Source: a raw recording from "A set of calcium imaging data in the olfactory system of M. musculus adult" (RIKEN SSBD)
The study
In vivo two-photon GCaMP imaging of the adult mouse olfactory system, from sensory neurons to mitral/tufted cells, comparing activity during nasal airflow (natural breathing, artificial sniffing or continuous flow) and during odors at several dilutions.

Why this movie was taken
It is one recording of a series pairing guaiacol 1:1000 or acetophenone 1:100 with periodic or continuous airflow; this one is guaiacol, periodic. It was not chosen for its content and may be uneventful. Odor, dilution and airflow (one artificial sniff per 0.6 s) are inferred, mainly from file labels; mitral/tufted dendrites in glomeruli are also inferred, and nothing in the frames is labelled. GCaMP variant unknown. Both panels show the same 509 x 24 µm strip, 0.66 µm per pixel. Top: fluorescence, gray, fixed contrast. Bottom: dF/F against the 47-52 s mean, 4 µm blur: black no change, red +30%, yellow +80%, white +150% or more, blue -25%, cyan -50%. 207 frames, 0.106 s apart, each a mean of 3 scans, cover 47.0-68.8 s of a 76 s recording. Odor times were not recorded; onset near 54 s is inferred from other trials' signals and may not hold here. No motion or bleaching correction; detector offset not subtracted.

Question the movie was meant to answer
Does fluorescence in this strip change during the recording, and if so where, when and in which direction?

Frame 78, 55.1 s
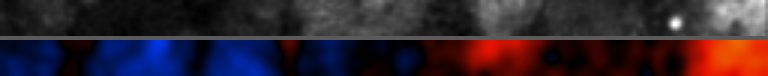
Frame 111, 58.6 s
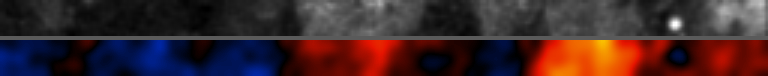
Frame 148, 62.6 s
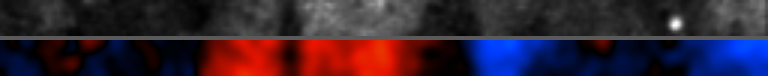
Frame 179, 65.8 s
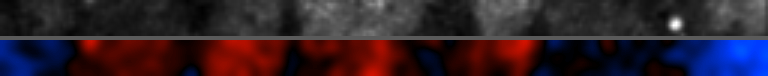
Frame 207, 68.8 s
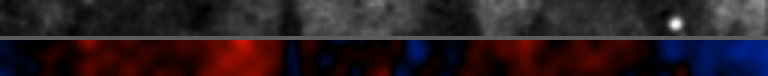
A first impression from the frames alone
A possible second switch near 64.3 s: the central plateau ends as the smaller glomerulus escapes its low state. Seen: the smaller glomerulus is strongly below its mean at 60.7–64.4 s, its lowest sustained stretch, although the first responder beside it has already gone quiet. At 65.0 and 65.6 s, close to the sniff phase of 62.6, 63.2 and 64.4 s, it is near its mean. The central kymograph falls abruptly from its plateau at about 64.2–64.3 s. Inference: the first responder alone cannot be holding the smaller glomerulus down late on; reciprocal inhibition between central and smaller glomeruli, or a common event such as an airflow or state change, would fit. The notes describe each recovery but not this near coincidence.

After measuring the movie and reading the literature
No shared switch shown after the smell ends
After an odor ends, one cluster of smell-relay nerve fibres fades over several seconds while a dimmed neighbour partly brightens, and three recordings with this odor do not show that the two change together in a sudden switch.

Tests that failed or could not be run come first. The rise of the smaller glomerulus is not significant as a step once slow fluctuations are allowed for (p=0.072 or 0.195). Coupling needs many trials and a manipulation; only three guaiacol trials were available to me, one under continuous airflow, with no airflow record. Mechanism is therefore untested.

What is seen: guaiacol strongly drives the first responder until about 60.5 s. The smaller glomerulus gives a transient, then stays below baseline; the central one rises, and rises again at odor offset. In this movie the smaller glomerulus recovers by about 0.1 dF/F after 63.9 s, more than its baseline fluctuations. It was no lower before this than during odor. The central signal falls over about 7 s, with a larger drop at 63.7 s but its steepest fall at 65.6 s. It is not an abrupt plateau end.

The paired change near 64 s appears in 0 of 2 guaiacol repeats. The smaller glomerulus changes there by -0.11 and -0.03, within baseline range. A significant central step occurs in one of three trials, at 65.5 s in movie 94, without a matching step in its neighbour.

Some measurements go the other way. Earlier recovery goes with earlier central decay in order across all three trials, a one-in-six chance; late detrended signals are anticorrelated in all three. Pairing different trials gave mixed results, and in 94 other glomeruli correlate similarly, so the link is not specific. The failure of suppression to deepen as the central signal grows says little, because the first responder stops at that moment. In three acetophenone movies the smaller glomerulus stays low with the central one near baseline, but after strong excitation.

Could processing cause it? Averaging three scans per 0.106 s and a 0.6 s sniff limit timing; two-sniff averages blur by about 1.2 s and would smear, not create, a shared step. The colour scale makes the gradual central fall look abrupt. The excerpt ends at 68.8 s, so full recovery is unseen. The strip is one thin plane with slow bead drift and neuropil overlap; gap subtraction keeps the rise. Unsubtracted offset affects sizes, not timing.

My reading is two odor aftereffects with no demonstrated link (about 65%). PMC13066794, the nearest paper opened, already reports lasting, anticorrelated OFF activity in mouse glomeruli. Only the timing link would be new, and it is not shown. The source paper was not found.

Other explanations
(a) Weak reciprocal or central-to-smaller inhibition, about 15%. For: same trial order of lags, negative late correlations. Against: no shared abrupt change; mixed trial control; negative correlations also with other glomeruli in 94 (right-edge -0.49, first responder -0.60, G1 -0.65), so not specific to C. Untested: no silencing or stimulation.
(b) Common airflow, state or slow neuropil event, about 10%. For: common late drift in 94 correlations, same trial order. Against: right-edge and first responder flat at 64 s. No airflow or breathing trace exists, so not excluded.
(c) Measurement effects (drift, overlap, averaging), about 10%. Bead drifts slowly in y by about 0.7 px from baseline to 61-63.8 s, no jump; gap subtraction keeps the S rise. Baseline period, 3-scan averaging and display are discussed in the full report.
Acetophenone: S stays at -0.67 to -0.76 from 62 s to about 67 s while C is within -0.13 to +0.12, in 3 of 3. So S can stay low without central excitation, but after strong S excitation and with another odor; this limits rather than refutes (a).

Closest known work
Nearest opened: PMC13066794 (passages). Same: mouse mitral/tufted glomerular calcium; OFF activity anticorrelated with ON activity and long lasting. Differs: population analysis, 5 s odors, no sniff-level timing between two neighbours. Left as new: only the proposed timing link, which is not established here.
PMC8059884 (passages): slow return of glutamate input after odor; suppressed M/T calcium nearly always accompanied by suppressed glutamate, little evidence for lateral inhibition there. PMC11908152 (passages): suppressed and excited M/T glomeruli and a model with interglomerular inhibition; no offset timing in the passages read. PMC3610170 (passages): awake trial variability explained by sniffing. PMC6397952 (passages): M/T cells signalling concentration decrements. Abstract only: PMC3578271, juxtaglomerular offset responses; PMC6565375, reciprocal inhibition between interneuron types.

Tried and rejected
Withdrawn from my first draft: that the S step is established (fails the autocorrelation test), that trial 96 reliably moves the opposite way at 64 s (within baseline range at 63.95 s; its -0.156 at 63.7 s is outside it), that the repeats show two independent effects, and that unchanged S depth is strong evidence against inhibition (confounded by first-responder offset).
Tested: step, kink, line and curve fits; AR1 surrogates; baseline jumps; mismatched trials and other glomeruli; ROI and gap controls; bead and duplicate frames. A significant central step exists only in 94, at 65.5 s, -0.17, p=0.007-0.012, without a matching S step. Not possible: 28 Hz raw data, all guaiacol trials of the series, airflow traces, optical silencing.

